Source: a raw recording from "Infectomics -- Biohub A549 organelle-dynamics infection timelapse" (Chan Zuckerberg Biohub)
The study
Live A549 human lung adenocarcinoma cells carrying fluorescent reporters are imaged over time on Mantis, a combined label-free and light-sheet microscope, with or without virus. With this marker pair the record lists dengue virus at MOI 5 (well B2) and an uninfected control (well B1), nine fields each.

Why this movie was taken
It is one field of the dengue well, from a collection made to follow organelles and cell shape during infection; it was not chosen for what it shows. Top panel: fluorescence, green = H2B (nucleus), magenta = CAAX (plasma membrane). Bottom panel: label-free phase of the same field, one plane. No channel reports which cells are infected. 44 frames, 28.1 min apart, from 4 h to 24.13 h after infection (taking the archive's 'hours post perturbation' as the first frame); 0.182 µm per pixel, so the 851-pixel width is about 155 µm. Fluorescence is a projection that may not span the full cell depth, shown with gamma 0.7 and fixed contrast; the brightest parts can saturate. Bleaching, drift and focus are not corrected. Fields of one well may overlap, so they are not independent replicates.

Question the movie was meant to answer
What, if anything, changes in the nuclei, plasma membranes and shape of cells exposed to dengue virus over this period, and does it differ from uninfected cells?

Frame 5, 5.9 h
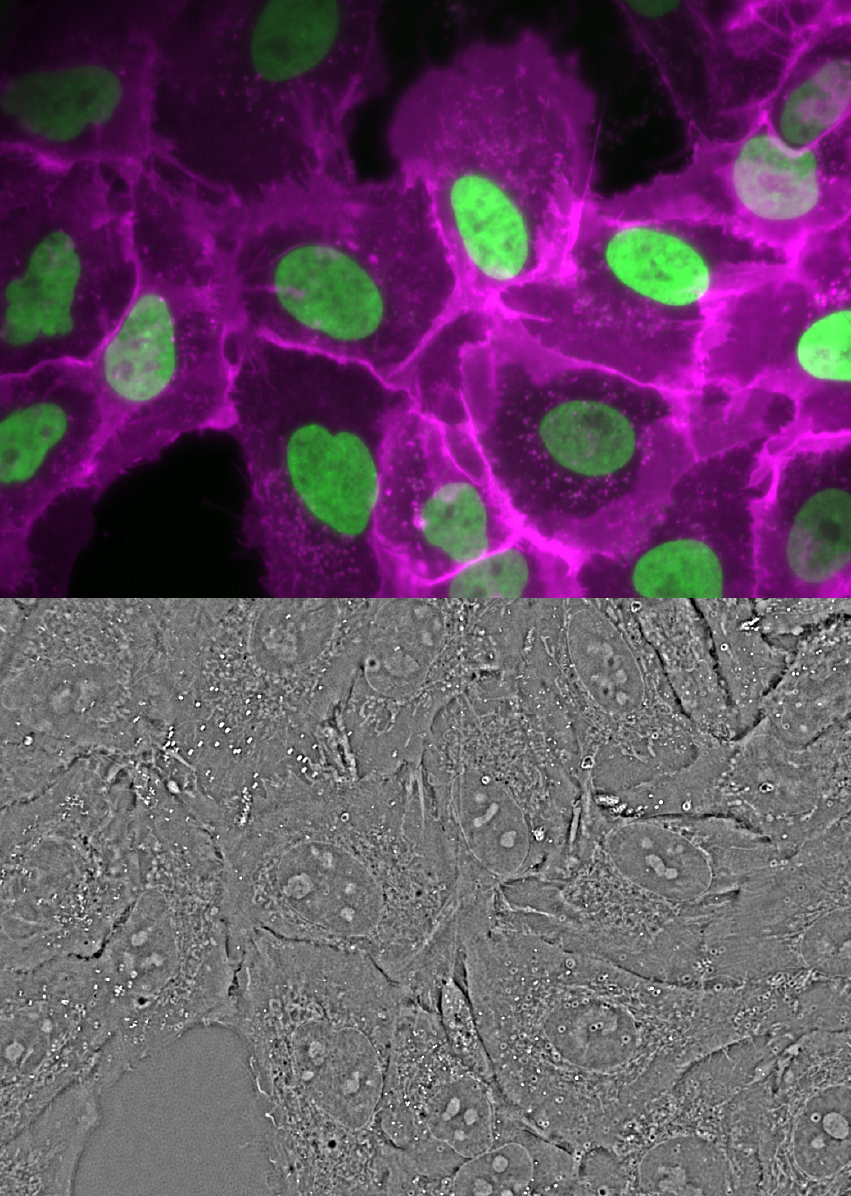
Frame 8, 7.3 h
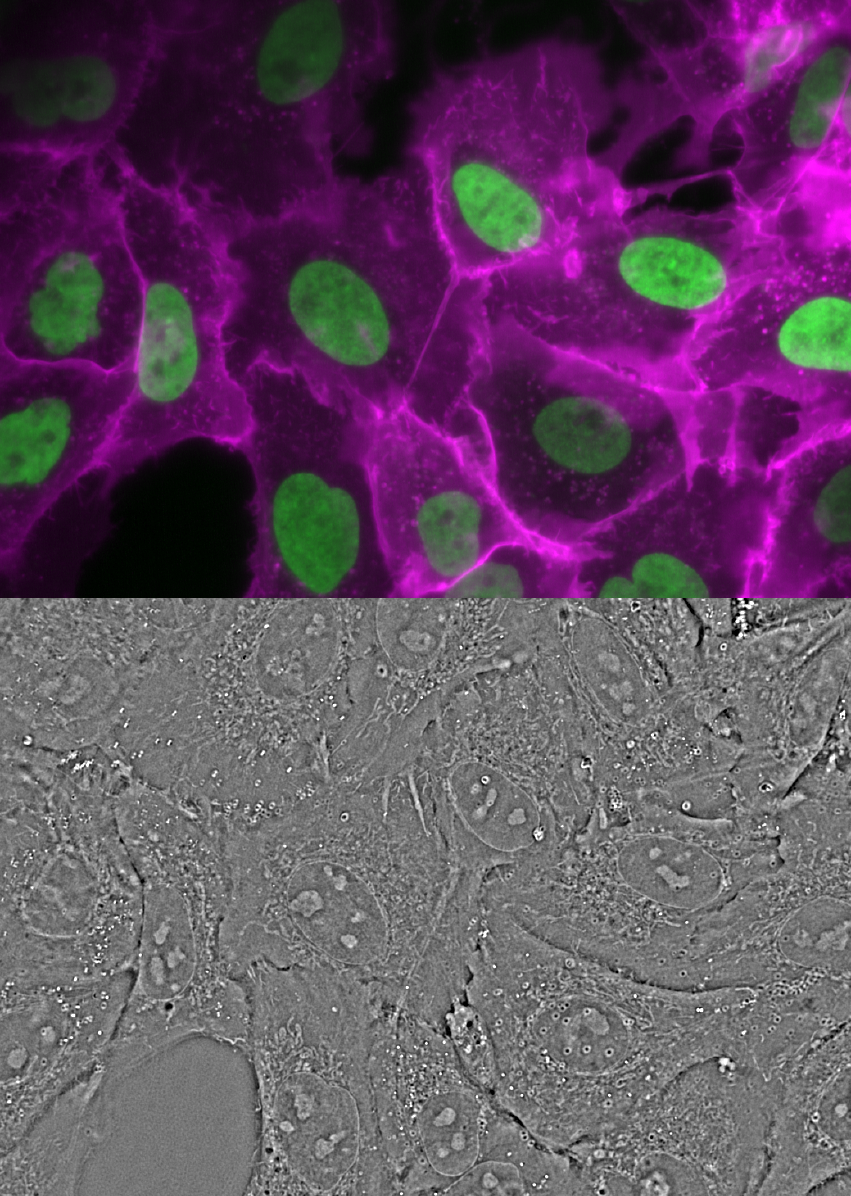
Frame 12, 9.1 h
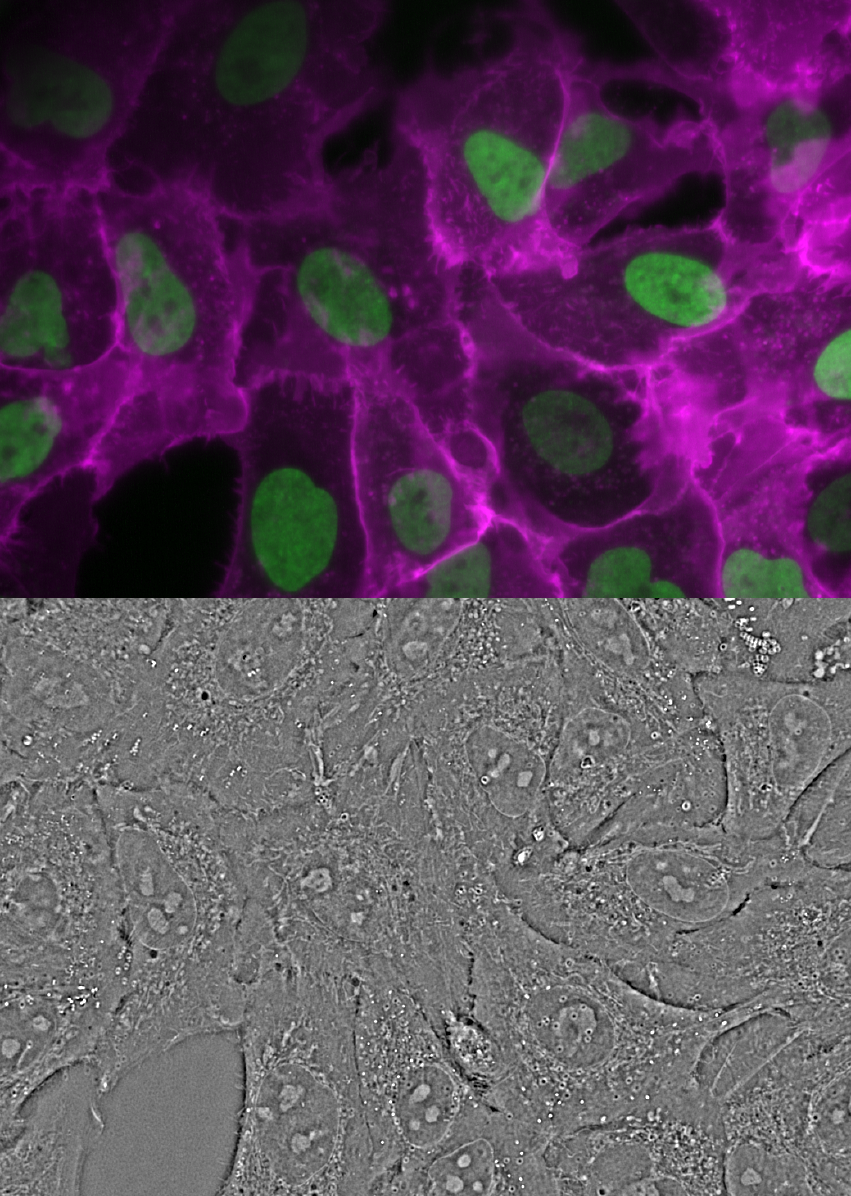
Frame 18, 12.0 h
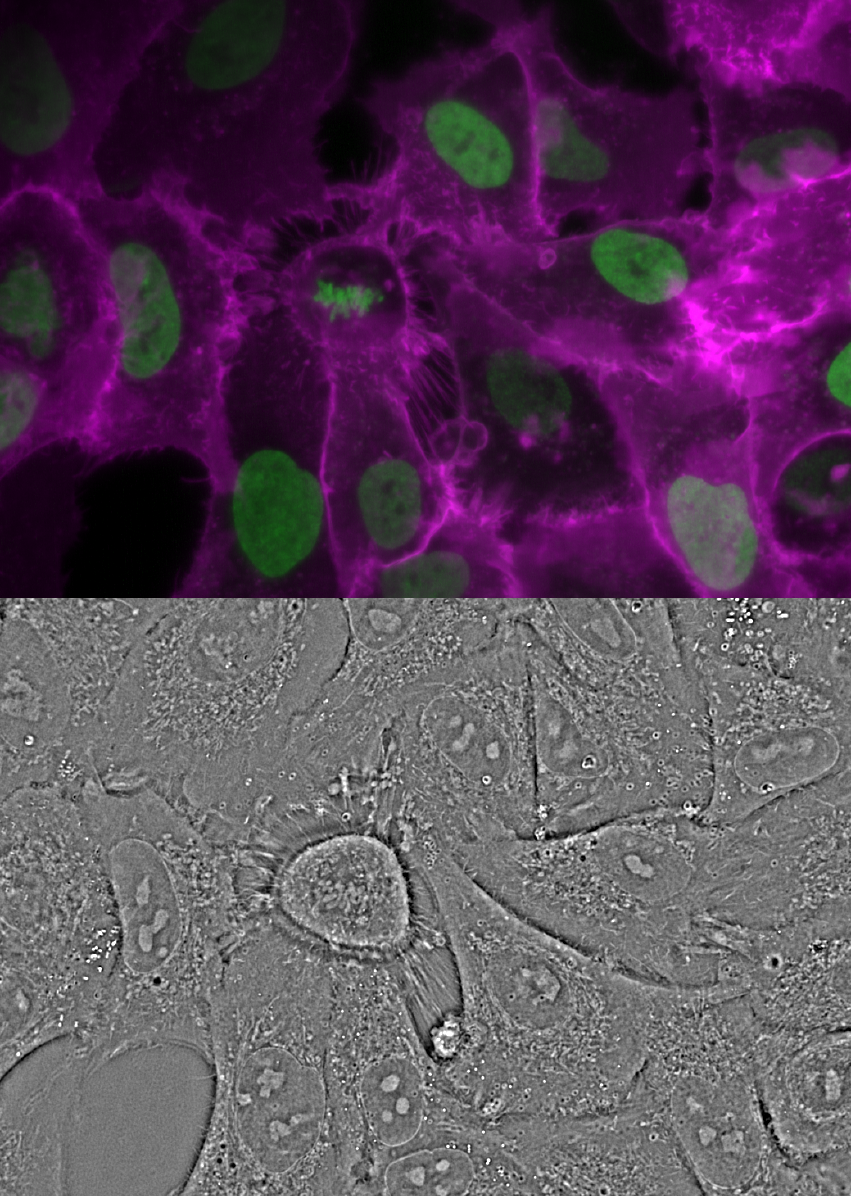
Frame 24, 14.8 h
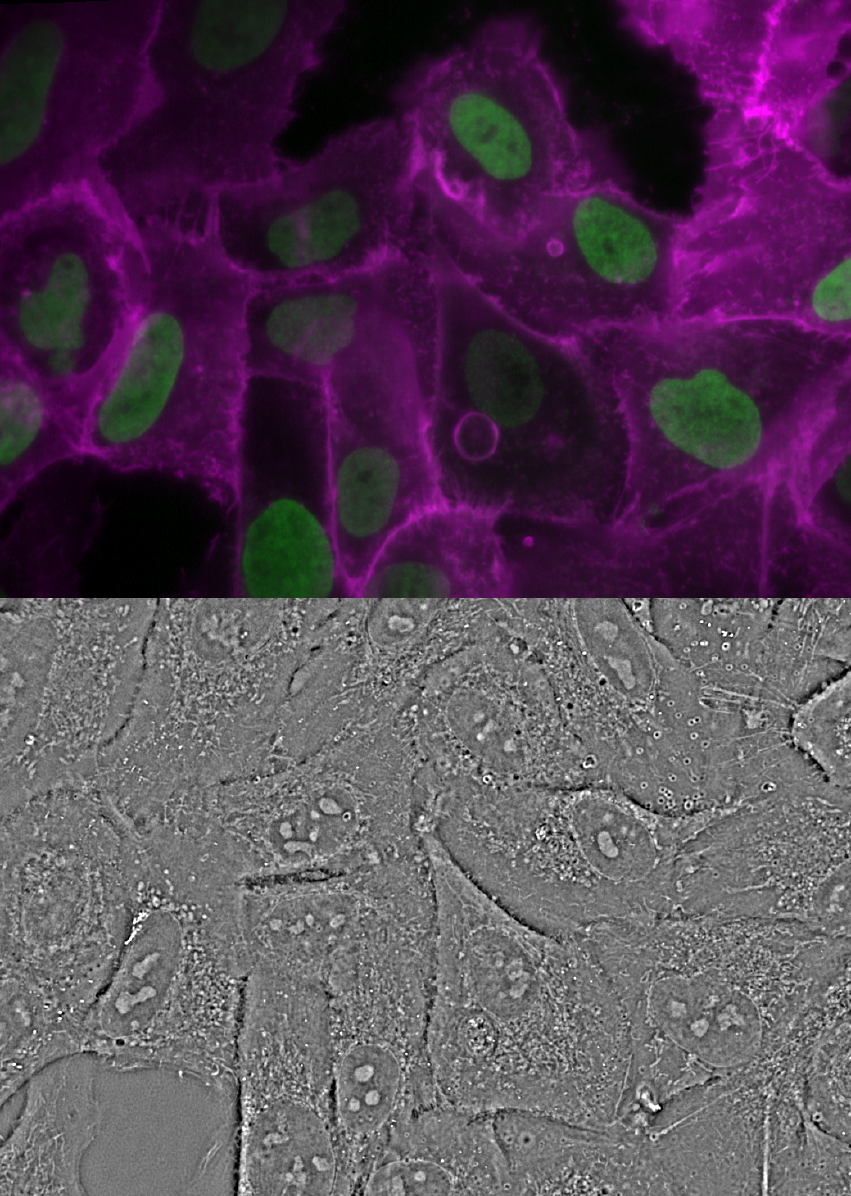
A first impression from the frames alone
A single small CAAX ring lasts about 8 h in the cell that later dies, and ends against its nucleus. Earlier notes missed this. A closed CAAX ring, roughly 3-4 µm across, appears at 7.3 h just where the large-lamella cell's rear junction thins to a tether. It can be recognised in almost every displayed frame to 15.7 h. It stays in this cell while the cell shifts, the gap to the nucleus narrows, and it touches the nuclear edge at 15.7 h, one frame before collapse. Inference: the neighbour may have taken up membrane pinched from the retracting cell (trans-endocytosis, or a migrasome-like body) into a vacuole that did not mature. It could also be a macropinosome or a surface bleb. Most macropinosomes are thought to shrink or fuse well before 8 h. Any link to the death is only a coincidence in one cell.

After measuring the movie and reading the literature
Membrane ring persists eight hours inside cell's outline
In one lung cancer cell, a small ring of cell-surface membrane appeared where it touched a neighbour and stayed for about 8 hours until the cell died; a larger ring lasted about as long in a nearby cell that survived, and whether the small ring was inside the cell was not tested.

What cannot be tested comes first. These movies give a depth projection and one CAAX colour, with no uptake or lysosome marker. Whether the ring was inside the cell, whose membrane it was, and whether it failed to mature are all inference.

What is seen: one ring in one cell. Where the large-lamella cell touches the cell below, a bright CAAX lobe is visible at 5.4-6.3 h. It is unclear at 6.8 h, and at 7.3 h a ring stands there. A ring is found in 19 of 19 frames to 15.7 h, and not just before or after. The ridge is mostly about 2.2 µm across, unsaturated, with the rim above its surround in every frame. A stricter hollowness test passes in 13 of 19 frames. The first reader's observation stands, with size slightly overestimated.

The path to the nucleus needs correcting. The gap rises to 11.6 µm, falls to 2.2, reopens to 4.3 and ends at 0.4. Between frames 15 and 21 the nucleus moved about 12 µm, the ring about 3 µm.

The birthplace favours membrane pinched from the contact. Phase is raised at the ring in frames 9-16, but low in frame 8 and mixed after 16, among equally bright granules and without a random-position control. I give this weight only as a hint of dense content. A slight green excess inside the ring in 18 of 19 frames could be crosstalk. A second structure in the field is clearer: a granular body becomes surrounded by a larger ring for about 8 h, then is exposed again at the edge of a cell that survives. So of two ring-bearing cells one died and one lived; no link to death follows.

Could projection have produced it? Gamma and clipping did not make the ring, and successive positions are close together. Projection could, however, make a surface bleb or open invagination look internal, and make ring and nucleus seem to touch. Sampling every 28 min cannot prove strict identity.

No equally long hollow run was found in 0 of 5 other fields at one threshold (13 detections against at most 6). At a stricter threshold the target's run is 6 and one uninfected field has 5. Uninfected cells also hold long-lived filled CAAX bodies. Rarity is therefore tentative and dengue specificity is not shown.

The record reports none of this. The nearest opened paper describes contact-driven membrane uptake, Eph/ephrin trogocytosis (PMC6781437); annular gap junctions (PMC4896261) are related. What remains new is one long-lived CAAX ring. Z-stacks, two-colour co-culture and a lysosome marker would decide.

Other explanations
(1) Surface bleb, bead, fold, or invagination still open to the outside (about 30%). For: projection cannot place it in depth; rim has spurs in frames 18, 21 and 25; it lies close to the border early on. Against: compact outline at consecutive positions for 8.4 h, away from the border later; blebs usually retract in minutes (established knowledge). (2) Large macropinosome (about 23%). For: size, ring shape, birth beside ruffled membrane; phase after frame 16 does not exclude fluid. Against: long life without clear shrinkage; phase above mean in frames 9-16. (3) Swollen endosome or degradative or virus-related vacuole (about 5%). No marker tests it; CAAX-rich and appears at a contact. (4) Successive different rings or an artefact (about 2%). Against: 19/19 frames, small steps between frames, no clipping; but 28-min sampling cannot strictly prove identity.

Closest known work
Nearest, PMC6781437 (opened, passages): Eph/ephrin trogocytosis; contact clusters pinch off and are internalised by the neighbour, and ephrinB1 marks retracting tails and puncta identified as single- or double-membrane vesicles. Same: contact, retraction, membrane uptake. Differs: receptor-expressing co-cultures or Xenopus, small puncta. What is left as new is only the persistence of one micrometre-scale CAAX ring for over 8 h in an A549 cell, with uptake unproven. PMC4896261 (opened, passages): annular gap junctions, double-membrane vesicles taken into one cell of a pair, generally >0.5 µm; connexin half-life 1-5 h; differs in marker and no matching ring in the passages read. PMC3485219 (opened, passages): non-professional phagocytes engulf aged red cells and deliver them late to lysosomes; differs: added particles. PMC11542918 (opened, passages): plasma-membrane-derived vacuoles in H2B/membrane-labelled MCF-10A followed to 24 h; differs: detached, actin-disrupted cells with fusing vacuoles. PMC7956485 (not opened): trogocytosis review. PMC4179697 (not opened): macropinosome review.

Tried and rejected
First ring detector timed out; its half-resolution version saw the target in 4 of 19 frames, so its negatives were discarded. The template detector finds 19/19 but also filled bodies, so a hollowness test was added (a check timed out). That test fails on 6 of 19 target frames, and at its stricter cut the difference from an uninfected field nearly disappears. Fixed phase speck as the ring's content: rejected. Ring travelling to the nucleus: rejected for frames 15-21, where the nucleus does most of the moving. Rarity as evidence for a dengue effect: rejected. Link to death: unsupported (1 died, 1 survived).

